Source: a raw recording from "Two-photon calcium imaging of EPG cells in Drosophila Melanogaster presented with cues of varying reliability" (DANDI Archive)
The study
The authors image EPG neurons, the head-direction (compass) cells of the Drosophila central complex, in head-fixed flies walking on an air-supported ball, with a bright stripe and/or wind as direction cues. They ask how cue reliability shapes the head-direction signal and how cues are combined and learned.

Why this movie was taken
It is one of many recordings across cue conditions, not chosen for its content. Adult female fly 40 (60D05/GCaMP7f) has wind as its only cue, in closed loop (it moves with the fly's own turns), in the final block after stripe and wind were paired. Two-photon view of EPG axons in the protocerebral bridge, which runs across the frame; each half maps the full circle of directions. GCaMP7f brightens with calcium. Top: fluorescence. Bottom: rise above each pixel's 20th percentile in this clip, with extra smoothing; leftover brain movement also shows there. Each frame averages 12 planes and 3 volumes, about 0.33 s apart, 0 to 59.5 s; depth is lost. Motion-corrected in plane, rotated, possibly mirrored; scale not recorded. Cumulative heading, sampled every 1.5 s, reaches about 611 degrees by 58.5 s, with fastest sustained turning around 33 to 41 s.

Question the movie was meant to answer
How does activity across the bridge relate to the fly's turning when wind is the only direction cue?

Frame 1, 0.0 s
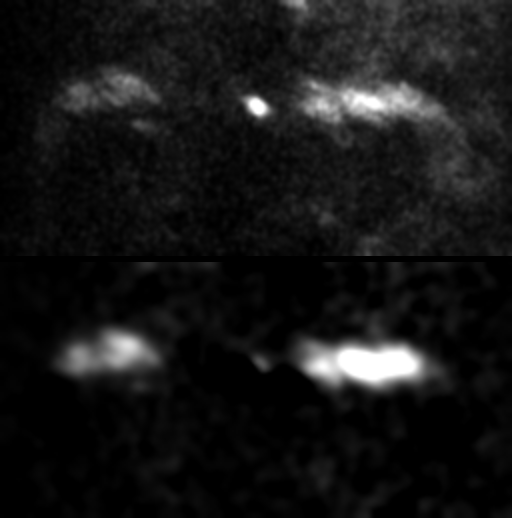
EPG neurons are the fly's compass cells. Their dendrites tile the ring-shaped ellipsoid body, and each sends an axon to one glomerulus of the protocerebral bridge, so each half of the bridge carries a copy of the full circle of directions. In other work, local excitation and broad inhibition confine firing to a single bump in the ring, which appears here as one active patch per half. When the fly turns, PEN neurons carrying angular velocity shift the bump, while ring neurons carrying sensory cues anchor it. Here wind is the only external cue, so the test is whether the bump keeps tracking turns without the stripe.

At the start the compass already holds a heading. GCaMP7f reports high calcium in a group of neighbouring glomeruli in the middle-to-inner part of one half and a weaker matching patch in the other, while the outer limbs are near baseline. The two patches fit two copies of one bump. Their unequal strength may reflect expression, depth or real asymmetry; one frame cannot tell. The compact bright spot near the midline barely rises above its own baseline, so it is probably persistently bright rather than part of the bump. Direction of travel cannot be judged yet.

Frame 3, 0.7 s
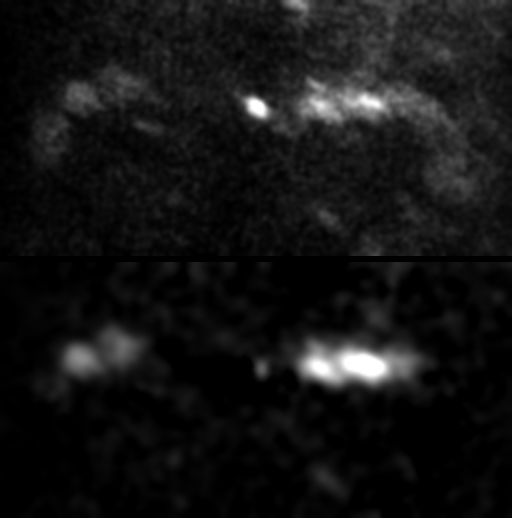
The compass bump starts a small shift as the fly turns, with both copies moving the same way along the bridge. In the stronger half, GCaMP7f falls steadily in the outer glomeruli of the patch while the ones nearest the midline brighten. In the weaker half, the inner glomerulus fades more than its outer neighbour, which becomes the brighter of the two, and the outer limb begins to light up. Activity therefore moves toward the midline on one side and away from it on the other. This is expected if both halves repeat the same circular map in the same order, and it supports reading the two patches as one bump.

The shift is at most about one glomerulus, and loss outweighs gain, so the bump is also weakening and narrowing. EPG neurons on the trailing side have probably lost drive, with calcium clearance making them fade after firing drops. PEN input is the likely driver, because the heading trace advances about 31 degrees over the first 1.5 s; one heading sample every 1.5 s is too coarse to time the turn against the shift.

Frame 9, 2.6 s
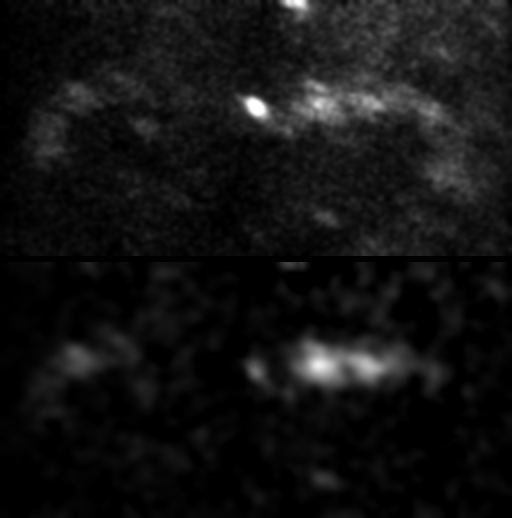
The compass bump keeps moving in the same matched direction while it weakens. In the stronger half, GCaMP7f falls most in the outer of the two leading glomeruli, so by about 1.6 s its neighbour toward the midline is the brighter, and the glomeruli beside the midline gain. In the weaker half, the inner glomerulus fades first and the one at the bend more slowly, while the outer limb stays lit and nearly matches the bend by 2.6 s. Both copies briefly swing back at 2.3 s. The net shift is about 40 degrees of the map, just under one glomerulus, for a turn of nearly 30 degrees, so the bump is following the fly rather than hovering.

The bump also dims. The fly's turning slows from about 31 degrees in the first 1.5 s to 13 in the next, and in other work EPG bump intensity rises with turning speed (PMC5440168), so weaker drive is likely. The glomeruli the bump is entering may also simply be dimmer. Slight brain movement may contribute, since a spot outside the bridge brightens meanwhile.

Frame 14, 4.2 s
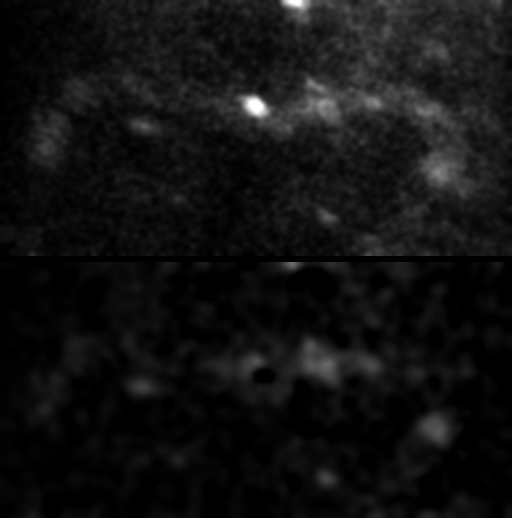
The compass bump moves on to the end of its map, which makes it look weaker than it is. In the stronger half, GCaMP7f falls fastest between 2.9 and 3.6 s in the two leading glomeruli, while the dim glomeruli nearest the midline stay bright for them. In the weaker half, the bend fades and the outer limb, still active, becomes the brightest part of that half from about 3 s. These are the two places one bump should occupy after moving this way. The rise-above-baseline view hides most of this, because the outer limb is active for so much of the clip that its baseline already includes activity. The bump has therefore not collapsed in place; it has shifted by about one more glomerulus.

The heading trace barely changes here (44 degrees at 3.0 s, 42 at 4.5 s), so this last step is drift or overshoot after the turn, with calcium lag blurring its timing. At 4.2 s the outer limb of the stronger half also brightens, after a slow rise from about 3.6 s. The ends of each half are neighbours on the circle, so this is probably the leading edge of the bump reaching past the end of the map.

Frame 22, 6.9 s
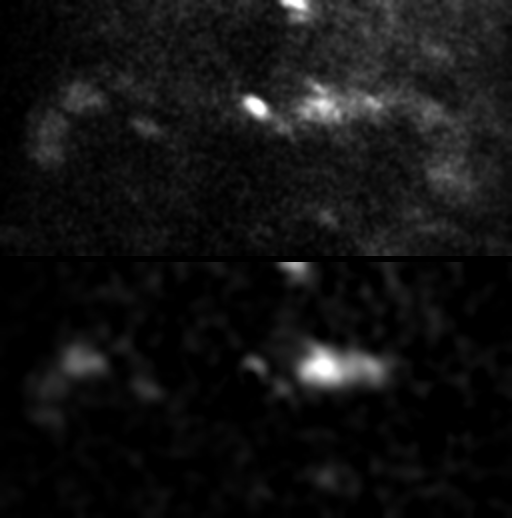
The compass bump swings back toward where it came from, by roughly 40 degrees of the map. In the stronger half, the inner leading glomerulus brightens mainly between 4.6 and 5.2 s, wavers until 6.5 s, then becomes its strongest for this interval at 6.9 s as its outer neighbour joins. The bend of the weaker half recovers in step, which supports two copies of one bump. The weaker half's outer limb stays lit throughout, so activity did not have to be rebuilt from silence.

The outer limb of the stronger half behaves as the other edge of the bump. It stays raised until about 4.9 s, wavers, and is back near its starting level by 6.9 s, when the inner glomerulus is brightest.

Heading rises slightly to 49 degrees at 6.0 s and then turns back, reaching 31 at 7.5 s, so the late part of the return probably follows a small reverse turn through PEN input. The earlier part has no matching turn; recurrent excitation settling the bump, or wind input through ring neurons, could account for it.

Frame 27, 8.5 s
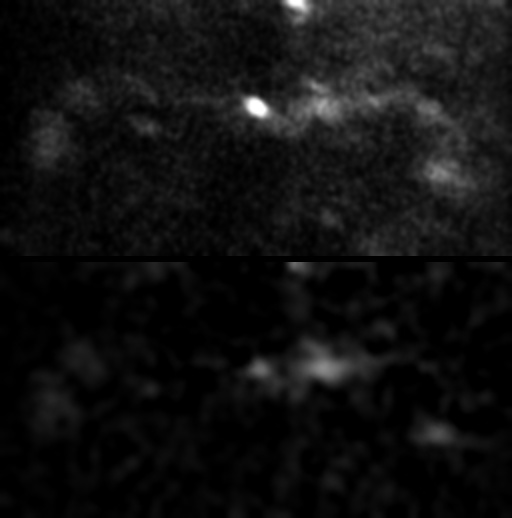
The compass bump reaches the end of its backward swing at about 7.5 s and then moves forward again. Until then, the outer neighbour in the stronger half rises to more than half the height of its leading glomerulus, and the bend of the weaker half is strong. From 7.8 s both lose GCaMP7f signal together. In their place, the glomeruli nearest the midline in the stronger half and the outer limb of the weaker half strengthen slightly, in the same matched direction as before. The change is about one glomerulus or a little less, so it is a shift with a dimmer bump rather than a fade in place.

The outer limb of the stronger half also brightens at 8.2 and 8.5 s. It lies just past the midline end on the circular map, so it is probably the leading edge of the same bump.

The heading trace reverses at about the same time, falling from 49 degrees at 6.0 s to 31 at 7.5 s and returning to 40 by 9.0 s. PEN input from these small turns is therefore a likely cause, although the bump moves further than the fly turned.

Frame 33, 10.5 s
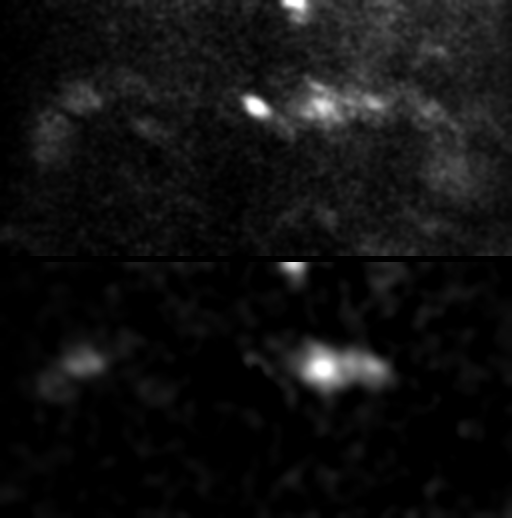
The compass bump swings back as the fly turns back. In the stronger half, the leading glomerulus near the midline stays weak until about 9.2 s, then brightens steadily to 10.5 s, joined by its outer neighbour. In the weaker half, the bend recovers while the outer limb, which had been the stronger of the two, loses some of its signal. The outer limb of the stronger half loses its rise by 8.8 s. Each change is what one bump retreating from the end of the map would give, and the total is about 45 degrees.

Heading falls from 40 degrees at 9.0 s to 19 at 10.5 s. This is the second small reverse turn with a matching backward swing, after the one at 7.5 s, so PEN turning input is a better explanation than a bump that dies and regrows at one heading. The swing is larger than the turn, so recurrent excitation or uneven brightness between glomeruli may exaggerate it. The midline spot does not brighten with the bump, which argues against brain movement as the cause.

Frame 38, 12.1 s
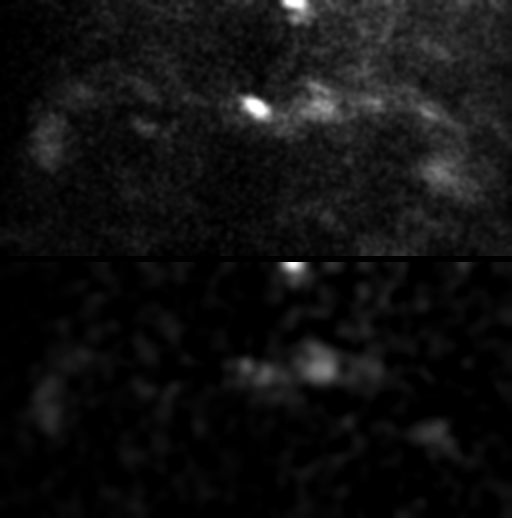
The compass bump moves forward again as the fly resumes turning. At 10.8 s both leading glomeruli of the stronger half are bright. The outer one then loses GCaMP7f signal first and is almost gone by 11.8 s, while its neighbour holds until about 11.4 s before dropping. Activity nearest the midline grows by 12.1 s, and although the flickering bright spot lies close by, the weaker half agrees: its bend fades from 11.4 s as the outer limb brightens. The outer limb of the stronger half, just beyond the midline end on the circle, rises at 11.8 and 12.1 s.

The centre moves by about 40 degrees, close to the fly's own turn from 19 to 56 degrees between 10.5 and 12.0 s. PEN input is probably carrying the bump toward the end of its map. The outer-limb rise recurs each time the bump tips this way, which fits a leading edge better than noise or a rival site.

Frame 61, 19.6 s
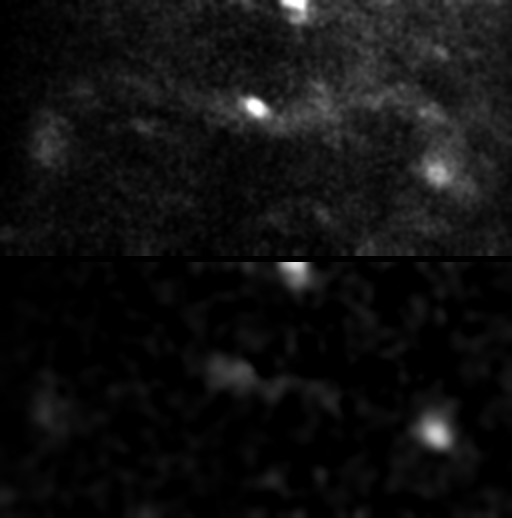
The compass bump straddles the end of its map, rocking back and forth while it creeps forward. In the stronger half, the inner glomerulus is strong at 13.4 s, the far outer limb takes over at 14.7 s, both are active around 15.7 and 17.0 s, and by 19.6 s the inner site is weak and the outer limb is at its brightest of this interval. The glomeruli between these two on the circle stay active all the while: the ones nearest the midline in the stronger half, and their partner, the outer limb of the weaker half, which is the brightest part of that half. A patch beside the midline in the weaker half rises and falls with the strong outer limb, as a second copy should.

The two alternating sites are therefore probably the edges of one bump spanning the end of the map, not rival headings. The fly turns about 80 degrees in these 7.5 s, but the centre of activity moves only about 45, so the bump begins to fall behind. PEN drive from slow turning may be too weak to push it steadily against recurrent excitation. Dim glomeruli near the midline could also hide part of the movement.

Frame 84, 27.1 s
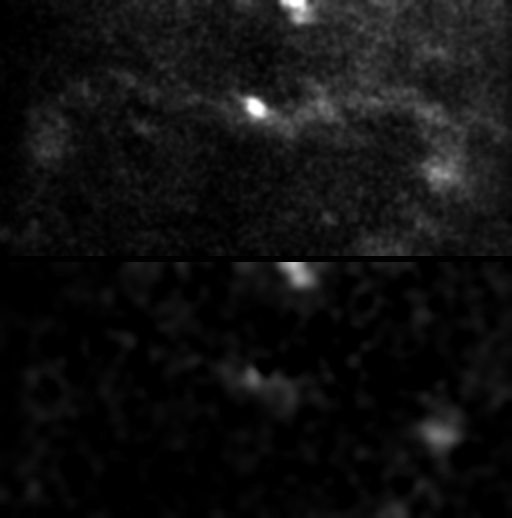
The compass bump now rests across the end of its map. EPG axons in the far outer limb of the stronger half stay active in every frame from 19.6 to 27.1 s. GCaMP7f clears in about a second, so a signal this long needs continued firing. The outer limb of the weaker half also stays lit and remains the brightest part of that half, which is easier to see in plain fluorescence than in the rise above a baseline that already includes its activity. These limbs correspond to neighbouring positions on the circle, so together they mark a bump that straddles the end rather than one that has left it. The patch beside the midline persists as the partner of the bright outer limb. The inner site of the stronger half gives only weak, brief rises.

The fly's heading dips at 21 s and then advances, for a net gain of about 30 degrees, while the centre of the bump shows no clear net movement. Recurrent excitation is probably holding it. Wind moves with the fly's turns, so a bump tightly anchored to wind should have crept forward; strong anchoring is not evident here.

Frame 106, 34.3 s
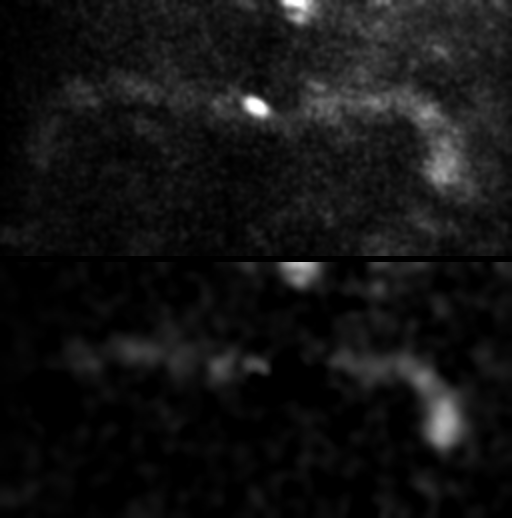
The compass bump stays put while the fly keeps turning, then jumps forward as the fastest sustained turning begins. EPG axons in the far outer limb of the stronger half brighten to a peak at 29.4 s and then fade until about 33.0 s, but the outer limb of the weaker half stays lit, so the bump has not failed. Heading advances about 60 degrees between 27 and 33 s without a clear shift of the bump.

From about 33.7 s the pattern breaks. The outer limb of the weaker half and its partner beside the midline in the stronger half lose signal together, the strong outer limb becomes bright, and by 34.3 s GCaMP7f spreads from it round the bend toward mid-bridge, ahead of the bump in its usual direction. The weaker half shows a fainter band from beside the midline toward its own bend, as a matched copy should. The jump is about 90 degrees in little more than a second, against roughly 40 turned, so PEN drive from the faster turn seems to be making up an earlier lag. Brain movement may add to so widespread a rise.

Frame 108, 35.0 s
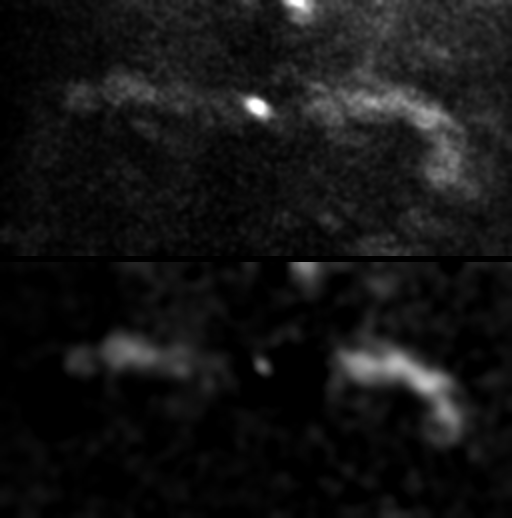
The compass bump is now rotating quickly during the fly's fastest sustained turning. In the stronger half, GCaMP7f falls in the far outer limb while the bend brightens by 34.7 s, and by 35.0 s the glomeruli further toward the midline have joined it. In the weaker half, the patch beside the midline fades as activity builds toward the bend, and the outer limb falls silent. Both copies therefore move in the same direction around the map as in the earlier drift. The peak in the stronger half passes roughly two glomeruli in 0.7 s, while the midline spot stays put, which argues against brain movement.

The fly turns only about 25 degrees in this time, so the peak outruns it and recovers ground lost while the bump sat still. PEN neurons carrying turn velocity are probably exciting EPG neurons on the leading side while inhibition silences those behind. Slow calcium clearance would keep the vacated limb faintly lit and widen the patch. The compass evidently moves without the stripe, but whether wind keeps it accurate cannot be judged here.

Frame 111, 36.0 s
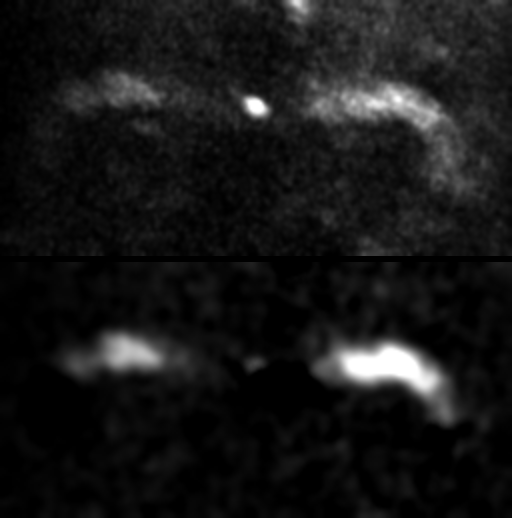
The compass bump keeps rotating in the same matched direction, but it now gains strength more than it travels. In the stronger half, EPG axons in the vacated outer limb continue to fade. The GCaMP7f peak passes from the bend at 35.3 s to the middle of the bridge by 36.0 s, when a faint leading edge appears nearer the midline. In the weaker half, the glomeruli toward the midline fade while the one near the bend brightens, with no clear gain farther out. This is roughly one glomerulus in a second, slower than the step just before.

Both copies brighten together while the midline spot does not, so EPG drive has probably risen. In other work, bump strength increases with turning and walking speed, and PEN input could both push the bump and amplify it. Slower travel would also let calcium build up in each glomerulus. Calcium lag probably helps keep the stronger copy several glomeruli wide.

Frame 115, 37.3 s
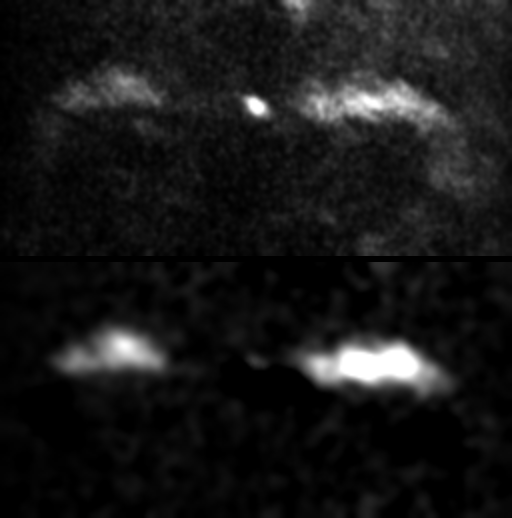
The compass bump keeps rotating in the same matched direction, handing activity from trailing to leading glomeruli while its core stays strong. In the stronger half, EPG axons around the bend lose GCaMP7f signal steadily and the last tail down the outer limb is gone by 36.9 s. The glomerulus on the midline side brightens over the same second, while the two core glomeruli remain active. In the weaker half, the faint activity toward the midline fades and the outer neighbour strengthens, supplying the leading-edge gain that was missing at 36.0 s.

The centre moves by no more than about one glomerulus, roughly 40 to 45 degrees of the map, in 1.3 s. The fly turns at about 37 degrees per second in this period, close to 50 degrees over the same time, so the bump is nearly keeping pace. PEN input is probably still recruiting EPG neurons ahead while inhibition silences those behind, with calcium clearance setting the pace of the fading tail. This is the best short-term match to turning so far, although wind and self-motion would both push the bump this way.

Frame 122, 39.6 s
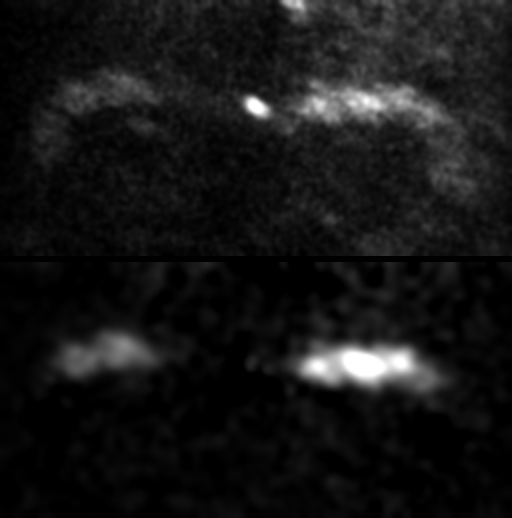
The compass bump now moves less than the fly and starts to lose strength. In the stronger half, the central EPG glomerulus stays the most active throughout. Its trailing neighbour, toward the bend, dims after 37.9 s, while the leading one toward the midline gains by 38.6 s and then only fluctuates. In the weaker half, the inner glomerulus loses GCaMP7f signal until its outer neighbour almost matches it. Both copies tip in the earlier direction, but by less than one glomerulus in 2.3 s.

The fly turns nearly 80 degrees over the same time, at a steady 35 degrees per second or so, so the turn has not slowed: the bump is following at about half speed. A hidden full rotation is unlikely, because calcium would have lit the vacated glomeruli. PEN drive may be failing to overcome the recurrent excitation that holds the bump. Wind anchoring is a poor explanation for the stall, because the wind moves with the fly's turns and should pull the bump onward. Lower EPG firing would explain the matched dimming.

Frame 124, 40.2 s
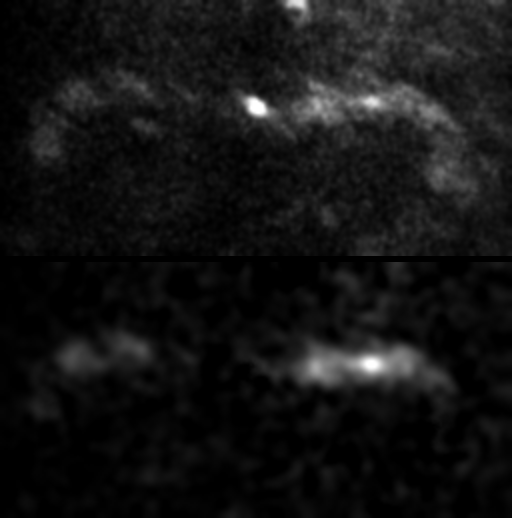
The compass bump loses strength quickly while its leading edge begins to reach the end of the map. In the stronger half, the same central EPG glomerulus stays the most active, but its GCaMP7f signal shrinks to a small core. Its trailing neighbour dims first, by 39.9 s, and the leading one follows by 40.2 s. In the weaker half, the inner glomerulus fades ahead of its outer neighbour, leaving a dim pair. Beyond that pair, the outer limb of the weaker half brightens slightly, and so do its partner glomeruli nearest the midline in the stronger half. The loss behind and faint gain ahead lean the same way as the earlier rotation.

The fly still turns at about 35 degrees per second up to 40.5 s by the coarse trace, so the dimming probably begins before the turn ends rather than because of it. EPG firing has probably fallen across the core, at close to the rate of calcium clearance. The bump had dropped behind the fly, so renewed movement now would be expected to make up ground. The surviving core suggests that recurrent excitation still holds the older heading.

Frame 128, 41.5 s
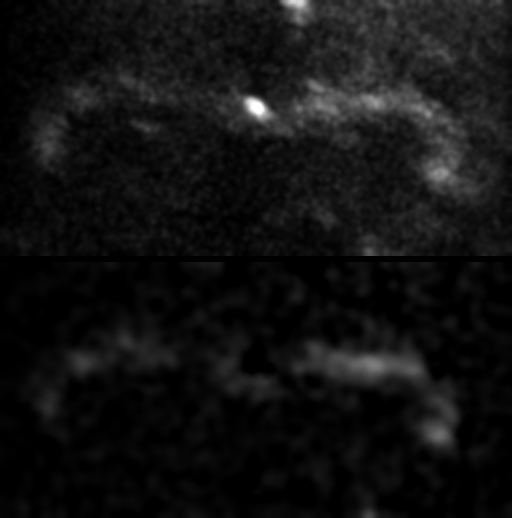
The compass bump crosses the end of its map as the fast turn finishes, leaving weak activity behind. The bright core drops sharply by 40.5 s, and its EPG glomeruli then fade more slowly as a flat band. Around 40.5 s the outer limb of the weaker half and the glomeruli nearest the midline in the stronger half are faintly lit, the next step in the usual direction. The outer limb of the stronger half follows: a faint rise at 40.5 and 40.9 s, a distinct GCaMP7f patch at 41.2 s and a stronger one at 41.5 s, with weak signal beside the midline where its second copy should be.

This order fits a forward crossing. Heading rises a little (499 to 510 degrees from 40.5 to 42 s), so there is no backward turn to carry the bump the other way, though weak activity at the bend keeps a brief backward link possible. The centre moves about 75 degrees for less than 20 turned, which makes up most of the ground lost during the fast turn. The band left at mid-bridge outlasts calcium clearance, so some EPG neurons at the old position are probably still firing and the signal is briefly split.

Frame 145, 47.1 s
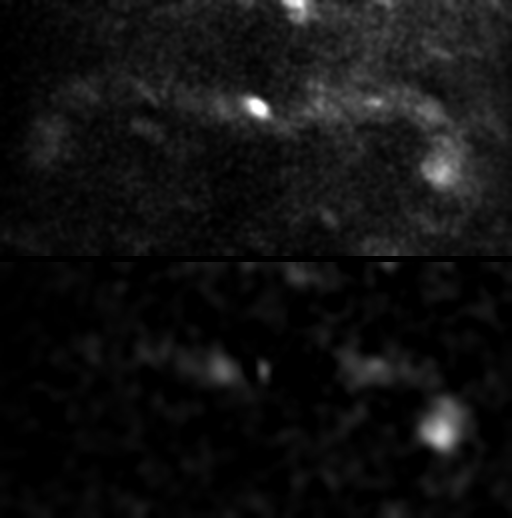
The compass rocks between two positions while the fly hardly turns, and the far outer limb of the stronger half gains the upper hand. EPG axons there brighten strongly by 42.5 s as the mid-bridge band dims, then weaken at 44.5 and 45.1 s while activity gathers nearer the midline and the outer limb of the weaker half rises slightly. By 46.1 s the strong outer limb has recovered, and at 47.1 s it is at its strongest, with only a faint mid-bridge remnant. In the weaker half, a patch beside the midline accompanies it closely and is clearest at 47.1 s, apart from the bright spot, which supports a second copy.

Heading falls by only about 15 degrees here and is almost constant from 45 s, so the rocking is generated inside the network. Part of it is probably one bump tipping across the end of the map; the mid-bridge band, separated by a dimmer bend, looks more like residual activity losing to shared inhibition.

The position itself makes sense. Near 495 degrees the fly faces almost the same way as at about 135 degrees, one full turn earlier, when the bump also lay around the end of the map. The compass has thus returned to roughly the same place for the same heading, which favours tracking over chance.

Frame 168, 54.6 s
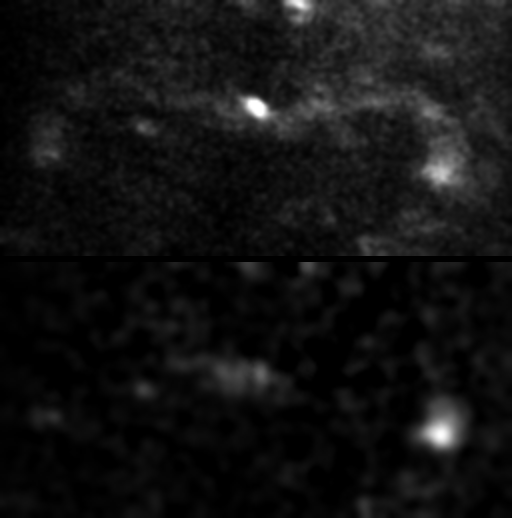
The compass bump holds its position while the fly turns away from it. EPG axons in the far outer limb of the stronger half stay active in every frame, and the mid-bridge band dims from 48.4 s and is essentially gone by 53.3 s. That slow clearance is what broad inhibition from a winning bump would produce.

GCaMP7f in the outer limb falls to about half at 52.0 s, yet by 53.3 s it is back in the same place and brighter than before. At 54.6 s it is still strong and more concentrated at the limb's outer end, a shift too small to call rotation. The patch beside the midline stays active, which supports a second copy, although the bright spot's flicker contaminates it.

The fly stands at one heading until 49.5 s and then turns about 100 degrees by 54.6 s, but the centre of the bump moves by less than 10. Wind in closed loop turns with the fly, so neither PEN input nor wind is updating the compass here, and recurrent excitation is probably holding a heading that is now out of date. Uneven brightness around the end of the map could hide part of a shift, but hardly all of it.

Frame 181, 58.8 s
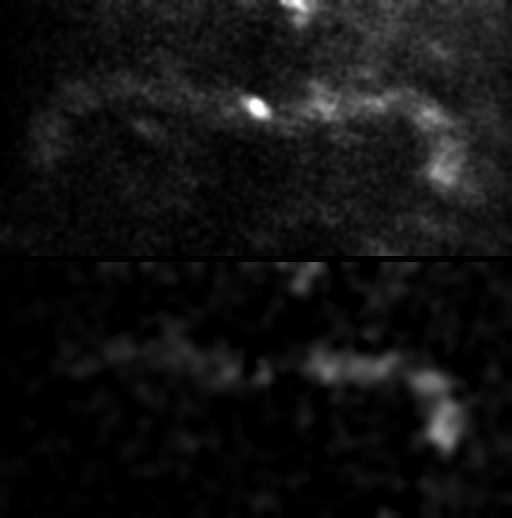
The compass bump rocks around the end of its map, then abruptly loses its compact shape. EPG axons in the far outer limb of the stronger half dim by 55.9 s while the outer limb of the weaker half brightens a little. The bump therefore seems to tip briefly back across the end of the map rather than simply fade. The strong limb recovers by 56.2 s, peaks at 56.6 and 57.5 s, and weakens again by 58.2 s. Recurrent excitation is probably still holding the position, because the fly, having turned well past it, adds only about 20 degrees here.

By 58.8 s GCaMP7f is raised from the outer limb through the bend and along the inner bridge, while a faint band in the weaker half extends from the midline toward its bend. This resembles the spread at 34.3 s, when the bump left this same sector for a fast rotation. A turning or walking burst may have raised EPG drive faster than inhibition could confine it; a rapid sweep blurred by slow calcium also fits. Direction is unproven from one frame, and brain movement may add to the rise.

